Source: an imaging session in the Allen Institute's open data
# Rewarded for what it already did: a motor cortex neuron that is most active long after a drink

Ten minutes into this task, control of a water spout passed from one neuron in a mouse's motor cortex to another. Success jumped at once from 43% of trials to 98%. It looks like very fast learning, but the second neuron would have succeeded on every trial before it was ever connected, and it was less active once it was. The first neuron grew more active after it had been dropped, as did several of its neighbours. The most abrupt change came in three bystanders, which burst together for three and a half minutes and gained the mouse nothing.

These cells were shaped more visibly by the animal's situation than by the reward rule. They followed how recently it had drunk, whether a trial was starting, and whether it was about to lick.

## The circuit and the task

Excitatory neurons in layer 2/3 of motor cortex receive sensory, thalamic and frontal input, excite one another, and drive the deeper cells that project to the brainstem and spinal cord. A brain-computer interface gives one of them an artificial job: its activity moves a device. The brain is not told which cell matters and has to find out from the consequences.

Mice can do this. In a study of the same kind of task, the controlling neuron's activity rose 2.2-fold within 40 trials while most neighbours changed little, and brief bursts carried the spout most of the way in the last second before reward (Daie and colleagues, 2026 preprint, PMC12991118).

Here a seven-month-old, head-fixed male mouse expressed the calcium indicator GCaMP in excitatory neurons. Eight hand-picked cells, called A to H below, were followed 19 times a second, about 125 µm deep in primary motor cortex. Activity is given as the percentage rise in fluorescence above a cell's slowly varying baseline, and differences as percentage points. It is an indirect measure of firing and includes light from surrounding tissue.

Each trial began with the spout withdrawing and, 0.18 seconds later, a tone. The spout then stepped forward, faster the further the controlling cell's brightness exceeded a threshold. If it made eight steps within ten seconds, the next lick released water. The first step was free, and the spout crept on about every 2.5 seconds even below threshold, too slowly to arrive unaided. After a reward, the controlling cell had to fall briefly quiet before another trial could begin.

Cell A had control for 46 complete trials over ten minutes. After a pause of about half a minute, cell B had it for 64 trials over twelve minutes. The mouse's earlier training is unknown. All measurements below come from this one session.

## Cell B could do the job before it was asked

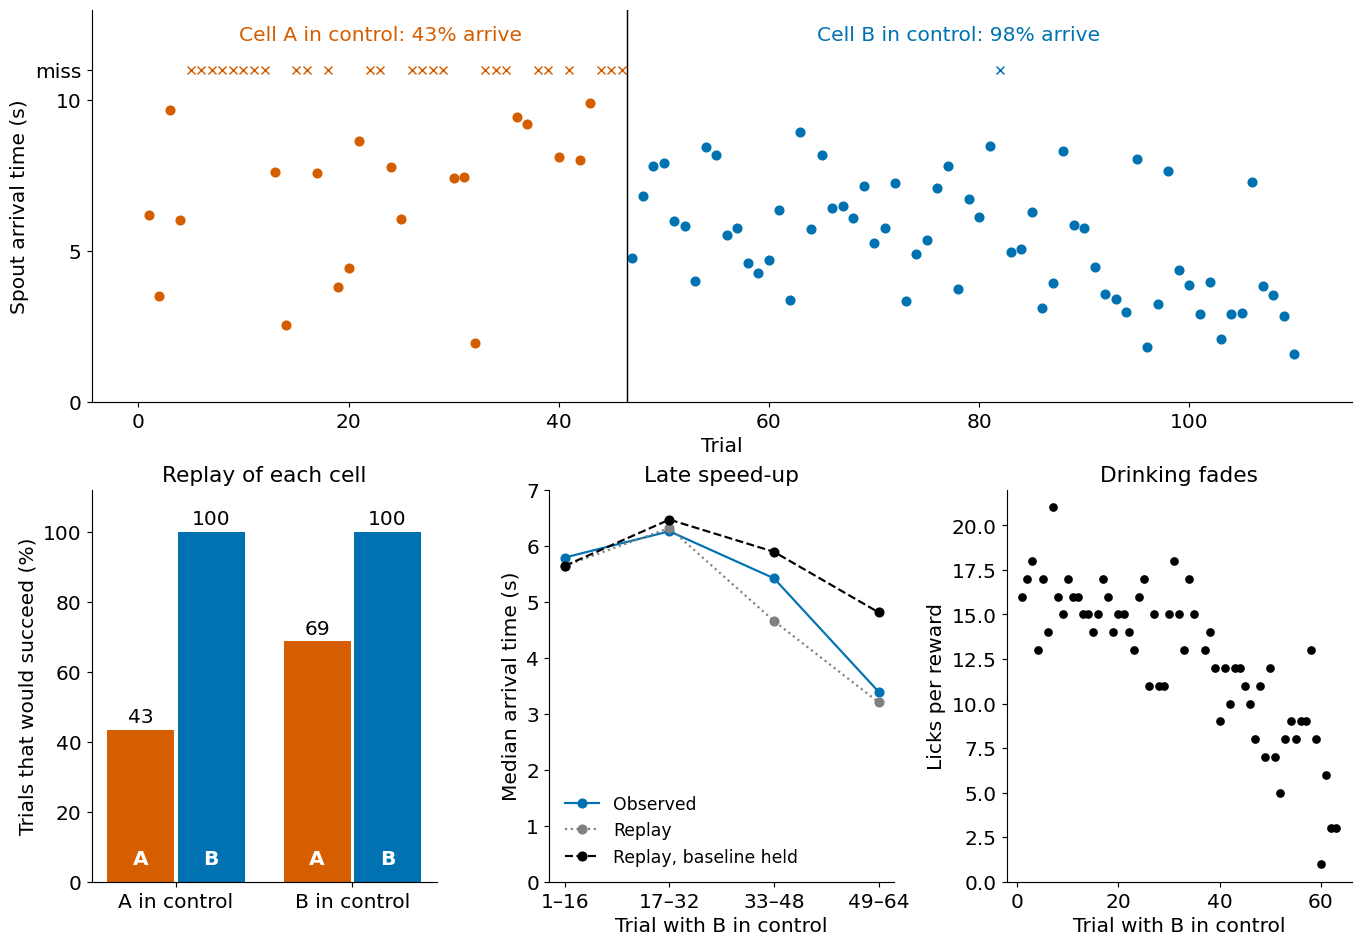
*Top: the time the spout took to arrive on each trial. Bottom: the success each cell's activity would have earned in each period, the late speed-up under cell B, and the decline in drinking.*

Cell A brought the spout in on 20 of 46 trials and showed no improvement. Halfway through its turn, the water valve's opening time was raised fivefold. The mouse's median delay in collecting water fell from 3.8 to 1.0 seconds, but A's success stayed put, at 10 of 22 trials before and 10 of 24 after. Cell B then brought the spout in on 63 of 64 trials.

The spout's rule is simple enough that any stretch of activity can be replayed through it to see what it would have earned. Such a replay reproduces the real outcome on 107 of 110 trials. B's activity from the first period, when it controlled nothing, would have won all 46 trials, in a median of 4.8 seconds. With B in control, the replayed time was slightly longer, about 5.3 seconds.

The difference between the two cells lay in their thresholds. A was above its threshold 15% of the time. B was above its own 46% of the time, close to the median setting used in the published task. Given an equally lenient threshold, A would have won 45 of 46 trials. Given an equally strict one, B would have won 44%. B's threshold was so close to its resting brightness that baseline and measurement noise alone would have delivered the spout, slowly, on perhaps a third to three quarters of trials.

Neither cell timed its activity usefully while in control. Sliding its activity to random times relative to the trials worked as well as the real timing. A probable reason that B changed so little is that there was almost nothing to correct: when nearly every trial pays, the outcome says little about which activity was right.

## Cell B grows active when the mouse goes without drinking

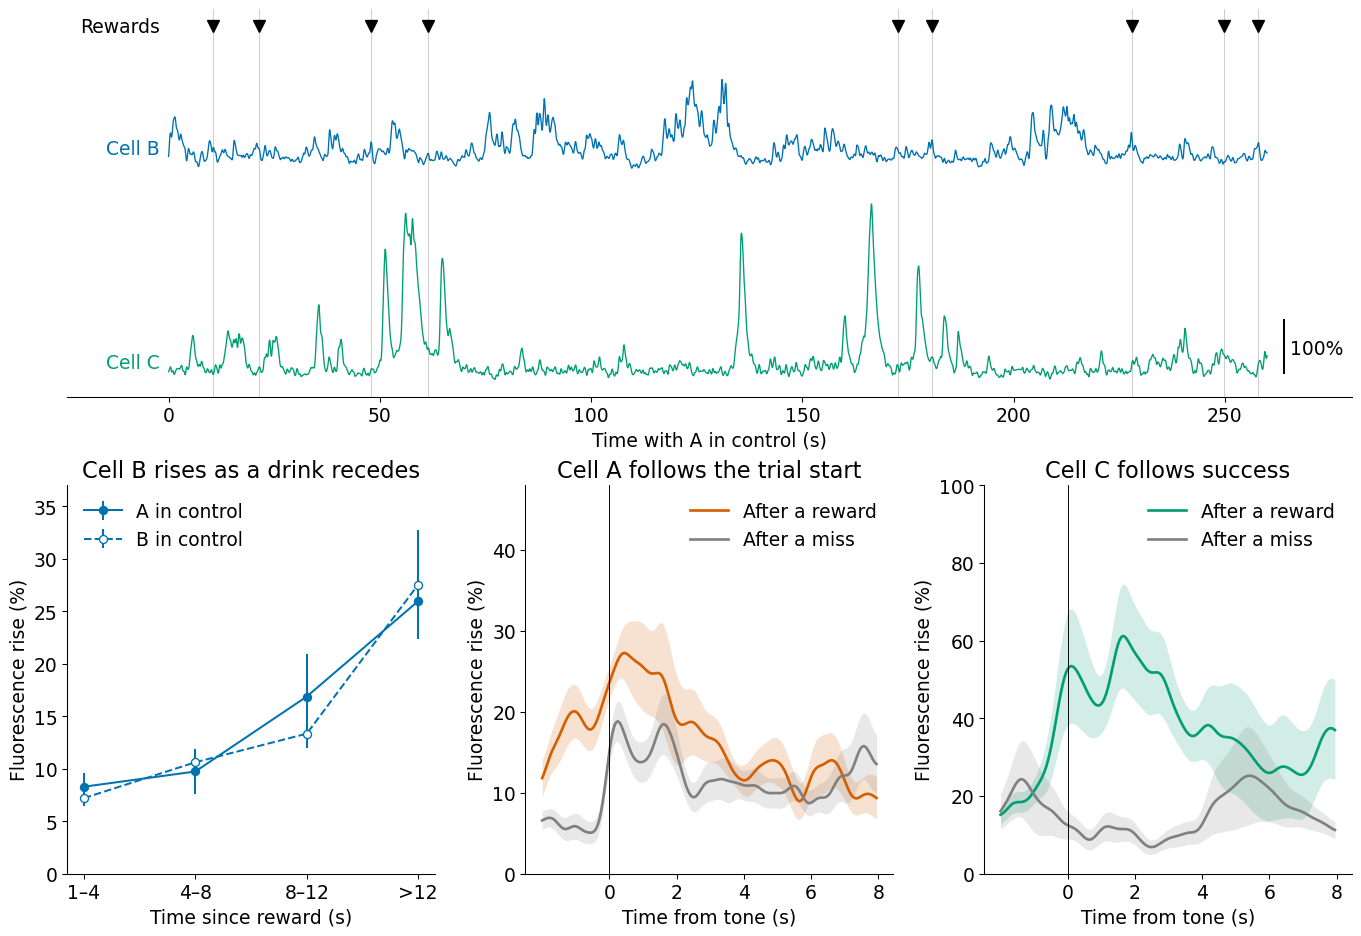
*Top: cells B and C during an early run of failures, when neither controlled the spout. Bottom: cell B against time since water, and cells A and C after rewarded and missed trials of the first period. Bars and bands are standard errors.*

Cell B was quiet after a drink and grew active as the drink receded. While A had control, B averaged 10% at four to eight seconds after a reward and 26% once twelve seconds had passed (p = 0.009 against time-shifted activity). When B had control, the figures were almost the same, 11% and 28% (p < 0.001). By then, however, the spout stood in reach and unlicked for 88% of the time beyond twelve seconds. B therefore seems to follow going without a drink, whether or not water is on offer.

Cell A fell between the same two intervals, by 7 points in the first period and 12 in the second. But the earlier interval coincides with the start of the next trial, which excited A after misses as well as rewards. At matching moments of the trial, A's fall was only 4 to 5 points and could be chance. B's rise remained 16 points in the first period (p = 0.03) and 12 in the second (p = 0.06).

This helps explain a paradox. After the handover, rewards rose from 2.1 to 5.0 a minute, so the long dry spells that favoured B mostly vanished. That is enough to account for the fall in B's average activity from 21% to 14%.

Meanwhile A's average rose from 13% to 18%. Its bursts that more than doubled its brightness numbered 2 while it had control and 13 afterwards, and in replay the disconnected A would have won 69% of trials. This was not peculiar to losing control. Cells E, F and G rose by as much, and 7 of A's 13 bursts came during their joint episode, described below.

Brain movement is a serious rival explanation for B's pattern, because drinking shifted the tissue by about 3 µm. B's contrast held in the first period when only moments with the brain near its resting position were compared (11% against 29%). But discounting everything that movement could predict cut the contrast from 16 to 7 points in that period, no longer significant, and from 17 to 11 in the second, still significant.

A likely mechanism is that B receives input about the animal's state and is favoured by waiting or stillness. If so, it forms a stabilising loop with the spout, in which success quiets B and failure rouses it. In replay of the first period, B was indeed faster after the mouse had missed than after it had drunk (3.9 against 5.5 seconds).

## Cell C carries the last success into the next trial

Cell C controlled nothing in either period, yet it distinguished past outcomes most strongly. In the first period it averaged 52% during the three seconds after the tone if the previous trial had been rewarded, and 10% if it had been missed (p < 0.001). It gave a large burst near the start of 14 of 20 trials that followed water, and 5 of 25 that followed a miss. The difference held with small and large rewards, and whether the new trial went on to succeed or fail.

The response then wore off. In the second period, when almost every trial followed a reward, C's early-trial activity fell from 52% in trials 2 to 16 to 23% in the next 16, and was 21% in the last 16 (p = 0.015, first against last). The cell itself did not fall silent. Its overall average was 25% in those first trials and 32% in the last, with its bursts now scattered through the trial.

One reading is that C signals a reward that is still valuable or unexpected. A plainer one is more probable. The next tone came about three and a half seconds after the water, around the end of drinking, and C may accompany a movement made at that point, such as resettling the forelimbs. Discounting brain movement reduced its difference from 42 points to 19, and C did not fall with time since reward in the second period. Either way, what happened on one trial changes the state in which this cell begins the next.

## Three bystanders switch on together, then subside

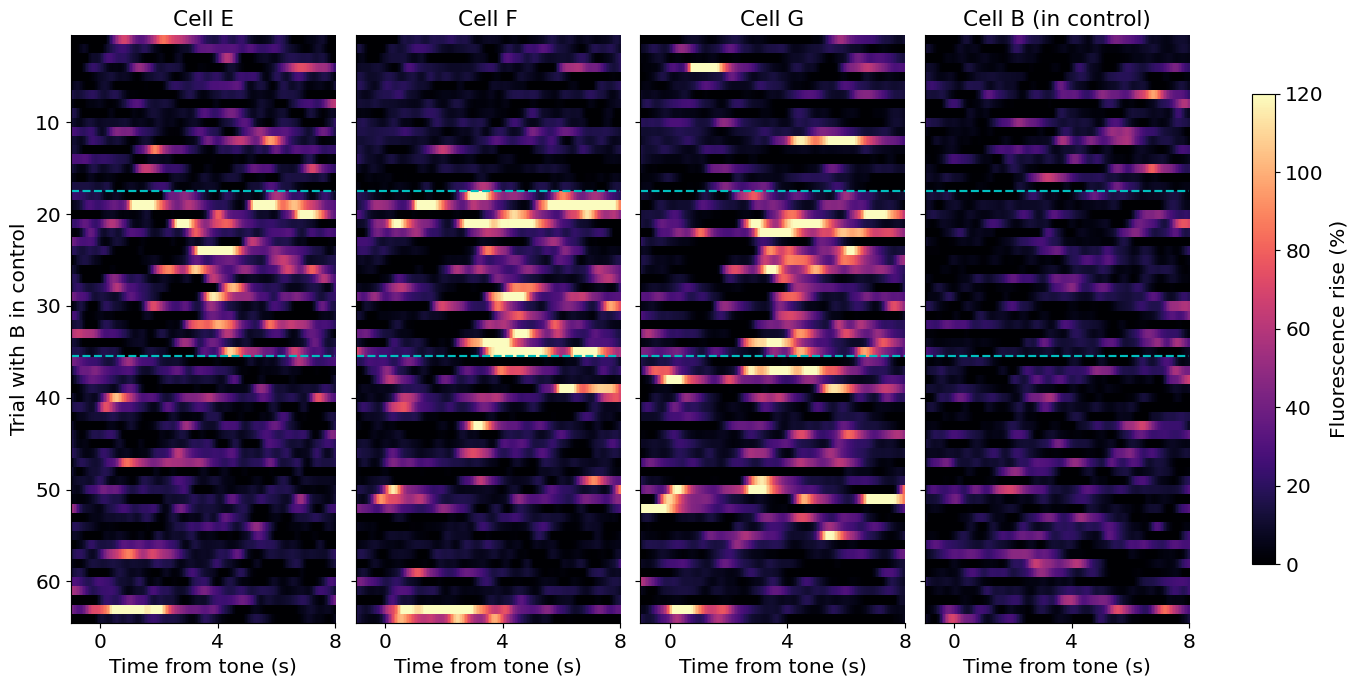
*Each row is one trial of the second period. Dashed lines enclose trials 18 to 35, when cells E, F and G became active in mid-trial. The controlling cell did not join them.*

For the first 17 trials under cell B, cells E, F and G were fairly quiet. Within about two trials, all three began bursting some three to five seconds after the tone. Their mid-trial activity rose from 14%, 9% and 11% to 37%, 53% and 49%. Their rates of large bursts rose from between one and three a minute to about ten each. Correlations between pairs grew from 0.35–0.40 to 0.56–0.63, and they rose within about 50 milliseconds of one another, with no resolvable leader.

The episode lasted 18 trials. Afterwards their mid-trial activity fell back to 15%, 19% and 23%, with G subsiding most slowly. The episode was noticed after the fact, but for each of the three cells such a concentrated run arose in no more than about one in a thousand random orderings of the trials.

It did not move the spout. Cell B's mid-trial activity was 11% before the episode and 12% during it. The spout took 5.8 seconds before and 6.3 seconds during.

Nor was it a general brightening. Cell A joined in on some trials, but the nearly silent cell H stayed flat and C did not rise. Discounting brain movement left the three responses essentially unchanged. The three also had separate bursts and largely independent noise, so they are unlikely to be one cell seen three times.

So sudden and reversible a change suggests that a shared input was switched on, more than it suggests gradual strengthening of local synapses. One guess is that the mouse adopted a new movement while waiting. Since nearly every trial paid, a useless action would have been followed by water as reliably as a useful one. The episode began just after the slowest trial up to then and broke up around the period's only miss, though two coincidences cannot establish a cause.

## Cells take turns through the trial

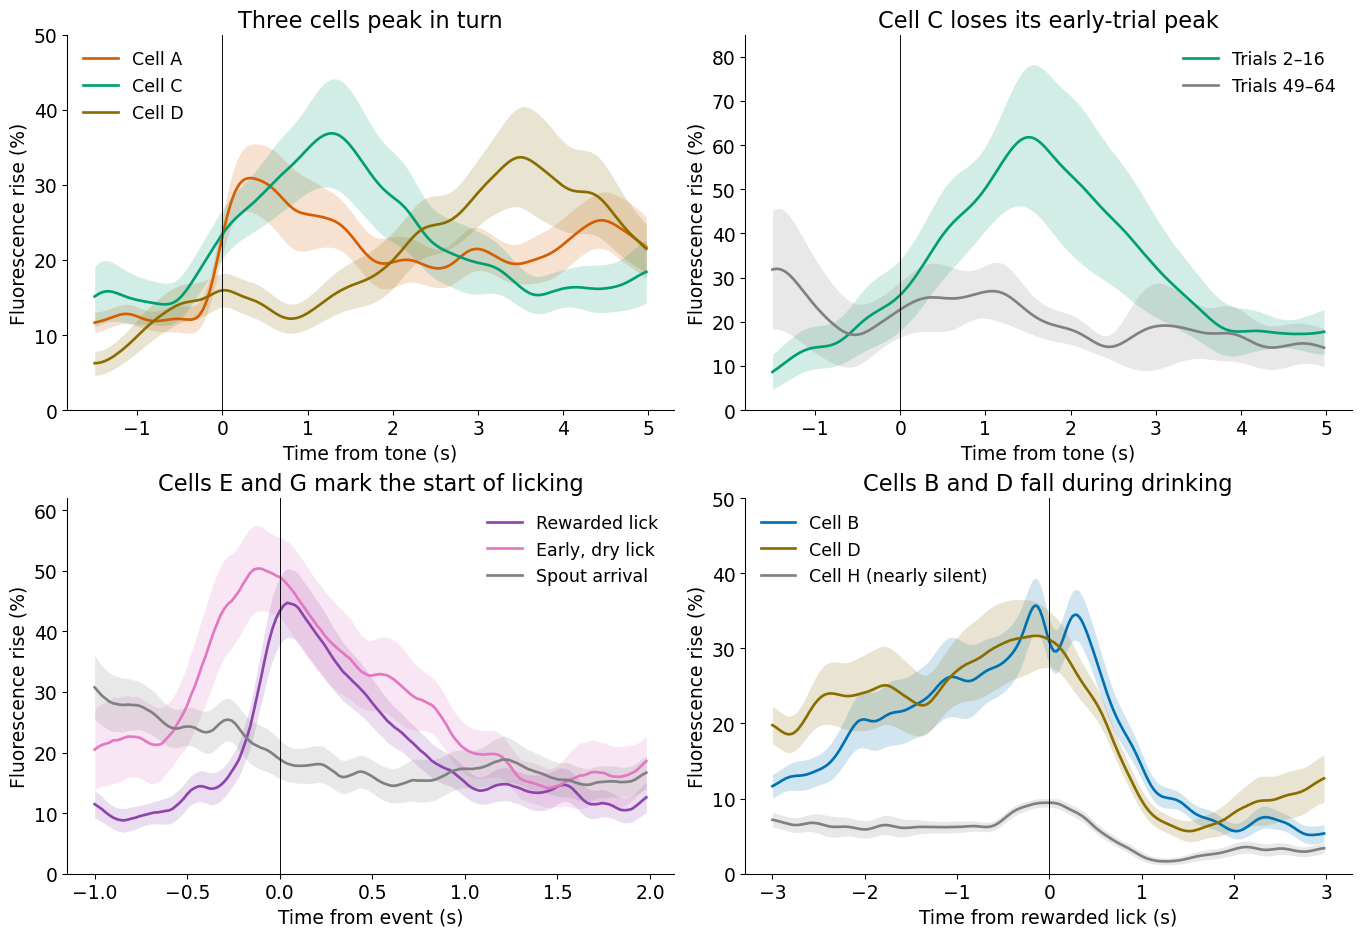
*All panels show the second period. Top: the order of three cells after the tone, and the loss of cell C's early peak. Bottom: activity around licking. On the left, E and G are averaged, and rewarded licks and arrivals come from trials where the mouse waited over a second. Bands are standard errors.*

Cell A opened the trial. It rose by 12 points in the first period and 19 in the second, and rose on about three quarters of trials. It was halfway up roughly 0.1 to 0.15 seconds after the spout started to withdraw, at or just before the tone. The sound or feel of the withdrawal is therefore a more likely trigger than the tone. This response did not habituate and, if anything, grew over each period.

In the second period A peaked about 0.5 seconds after the tone, C at 1.2 seconds and D at 3.4 seconds. The same order appeared separately in odd and even trials. It is a broad tendency built from intermittent bursts. In the first period the order was unreliable and D's mid-trial rise was not significant. The remaining cells could not be placed in a reliable order.

Larger recordings in this task find that neurons collectively tile the trial (Daie and colleagues). In this handful, the order probably reflects separate inputs tied to successive events: the spout leaves, drinking ends, and the spout draws near again. Nothing here shows one cell driving the next.

## Cells burst as licking starts and fade as it continues

Cells E and G, two of the three bystanders, gave a sharp burst as the mouse began to lick, rising by 25 and 30 points in the second period. Cells A, C and F rose by 10 to 14. E and G were halfway up about 0.1 seconds before the tongue touched the spout. They were halfway down again 0.4 to 0.5 seconds after contact, although licking went on at nearly eight licks a second.

The mouse's own timing helps separate the possible causes. On 33 trials it left the spout waiting for more than a second. E and G did not rise when the spout arrived, but rose by 28 and 31 points at the eventual lick. On 18 trials the tongue reached the spout a step or two early and got no water, and they rose nearly as much, by 28 and 24 points. Their bursts can thus occur without arrival or reward. They probably reflect the start of licking or a postural adjustment that goes with it, as either a command or feedback.

The size of these bursts varied with the bystanders' episode. Rewarded licks drew 53 and 50 points during it, against 16 and 24 in the rest of the period. Early licks outside it drew only 9 and 18 points, which could be chance. In the first period, rewarded licks drew about 15 points and the eight early licks no clear response.

The episode may therefore have consisted of vigorous attempts to lick at a spout still out of reach. Against that, early tongue contacts were no more common during the episode than before it (7 of 18 trials against 7 of 17). Licks into the air would have gone undetected.

Between one and two and a half seconds into drinking, all eight cells lay 3 to 10 points below their averages for the second period. B fell from 20% before the lick to 8%, and D from 24% to 8%. Part of this is probably shared background light or tissue movement, since even cell H dipped, and discounting movement halved D's fall. B's fall survived, but B had to be active beforehand to bring the spout in. No comparable fall across all the cells appeared in the first period. These cells seem more engaged by starting a lick bout than by sustaining it. Calcium signals cannot say whether the quiet reflects inhibition or lost excitation.

## The spout came fastest as the mouse lost interest

One result does look like learning. Between the first and last 16 trials under cell B, the median arrival time fell from 5.8 to 3.4 seconds (p = 0.002).

Half or more of that gain came from a slow 9% rise in B's baseline brightness, which carried it towards the fixed threshold. In replay, holding the baseline steady shrank the improvement from 2.4 seconds to 0.8, no longer significant. The rise was not special to B. Baselines of the other cells changed by between −7% and +25%, and the tissue drifted sideways by about 3 µm. An optical cause is likely, though a rise in steady firing could contribute.

Some change in B's activity remained. In the first three seconds of the trial it rose from 8% to 15% (p = 0.007 for the trend), though even the nearly silent H rose from 5% to 7%. B's activity in the second before reward, where the published study found growth, was unchanged at 27% and 28%.

Meanwhile the mouse was apparently becoming sated. Licks per reward, counted over roughly the first two seconds of drinking, fell from a median of 16 to 8, and the last two rewards drew three each. On the final trial the spout arrived in 1.6 seconds, the fastest of the session, and stood unlicked for the remaining 28 seconds of the recording.

B's earlier activity may be a small learned change. It may also be that briefer drinking released B sooner from its quiet spell after reward. Shorter bouts did precede greater activity in B (correlation −0.42), but the link weakened to −0.21 and was no longer significant once time in the session was allowed for. The two explanations cannot be separated here.

## What this adds

Movement-related activity is known to be widespread in the mouse brain and strongest near the motor periphery (Wang, Kurgyis and colleagues, 2025, PMC12779545). A neuron chosen to run an interface therefore comes with ties to the body and to the animal's state. In this session, B was most active long after a drink both before and after it took control, and the cells whose activity grew were ones that controlled nothing at the time.

Eight selected cells, two short periods and no video cannot show how common this is, or what longer training would have done. The session does suggest a testable idea. A cell that is quiet after drinking may give steady performance with little learning, because each failure produces the activity that ends it.

